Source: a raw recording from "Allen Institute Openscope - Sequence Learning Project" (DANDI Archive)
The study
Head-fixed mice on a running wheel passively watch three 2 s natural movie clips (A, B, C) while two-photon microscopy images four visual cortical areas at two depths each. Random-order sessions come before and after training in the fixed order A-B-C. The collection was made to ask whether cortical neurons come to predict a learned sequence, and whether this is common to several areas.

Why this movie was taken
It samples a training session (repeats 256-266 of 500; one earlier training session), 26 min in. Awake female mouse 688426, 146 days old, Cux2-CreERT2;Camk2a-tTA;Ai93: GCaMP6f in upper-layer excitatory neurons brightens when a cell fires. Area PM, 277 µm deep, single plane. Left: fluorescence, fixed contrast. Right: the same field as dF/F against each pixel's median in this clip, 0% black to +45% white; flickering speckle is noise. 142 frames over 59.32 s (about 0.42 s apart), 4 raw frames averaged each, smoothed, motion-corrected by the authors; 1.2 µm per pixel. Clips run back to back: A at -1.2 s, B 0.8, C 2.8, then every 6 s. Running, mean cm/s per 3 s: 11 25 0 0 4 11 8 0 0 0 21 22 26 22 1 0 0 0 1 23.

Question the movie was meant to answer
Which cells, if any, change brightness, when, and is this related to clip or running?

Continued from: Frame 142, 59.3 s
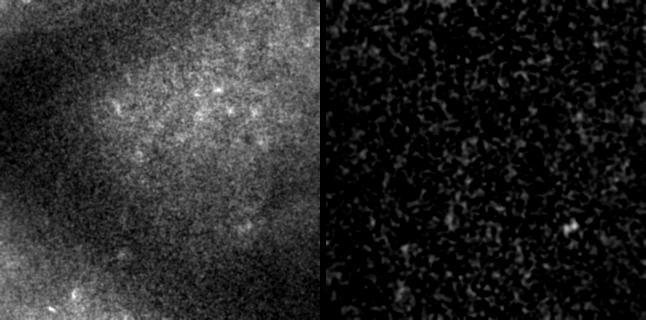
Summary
Cux2-lineage excitatory neurons in area PM combine visual, recurrent and state-related input. A spike burst admits calcium, GCaMP6f brightens, and the signal usually decays within about a second. Over this minute firing was sparse: among the sources that ever lit up, none to two were more than 20% above their medians in 126 of 142 samples, against a silent or undetected majority.

A few neurons returned in the same clip. One haze neuron fired early in clip C in eight of ten presentations: strongly at 15.1, 27.3, 33.2, 51.7 and 57.2 s, weakly at 3.4, 39.5 and 45.9 s. Another fired late in clip B at 14.3, 20.2 and 32.0 s, and weakly at 8.4 and 38.7 s. A third was active in clip A at 0.0, 5.5-6.7, 23.6 and 47.5-48.0 s, but also at 56.8 s, as B ended. Many others, some very strong (37.4, 56.4, 58.1 s), fired in one cycle only. Lulls came both at rest (21.9-22.7 s) and during fast running (36.2 s).

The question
The movie shows which cells brighten and when, and for a few it points to the clip. When each cycle was shifted at random, none of 4,000 shuffles matched the clip C neuron's repeatability and about 1 in 4,000 matched the clip B neuron's; both survive correction for the 52 sources tested. The clip A neuron's (about 1 in 200) does not. Most active cells showed no reliable clip preference, and all responses varied from cycle to cycle.

No source followed running convincingly: the largest correlations, about 0.3, do not survive correction, and the number of active cells was only weakly related to speed (r = 0.20, within chance). The clip C neuron responded strongly at rest and while running, though both misses came at rest or as the mouse stopped. In a larger survey, PM activity during visual stimuli was on average slightly lower with faster running, with cells of both signs [PMC8967903]. The fixed order leaves prediction untested, because clip and place in the sequence always coincide.

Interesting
1. The clip C neuron often fires 0.3-0.9 s after C begins. The content of C, the end of B, or a learned position in the sequence could drive it. In a random-order session of the same mouse two days later, the soma at the matching position fired with no preference for C, also bursting in B and during blank screens. Confidence in its locking here is good, in its cause low, since identity across days is unproven. Match the cell across sessions and compare its C responses after B with those after other clips.

2. Two somata about 26 µm apart were active together in clip C at 15.6-16.4 s, weakly in one, and at 34.1 s. Shared input or a local connection could explain this. Confidence in coactivity is moderate, in its cause low. Test whether their trial-to-trial fluctuations correlate beyond clip and speed; paired recordings could test connection.

3. Three neurons brightened at 56.4-56.8 s, around the change from rest to running, including the clip A neuron outside its clip. Rising arousal could recruit them, but late-B input could too. Resting structures stayed sharp, so depth shift is less likely. Confidence is low. Align activity to many running onsets with pupil size, and check a calcium-independent fluorophore for movement.

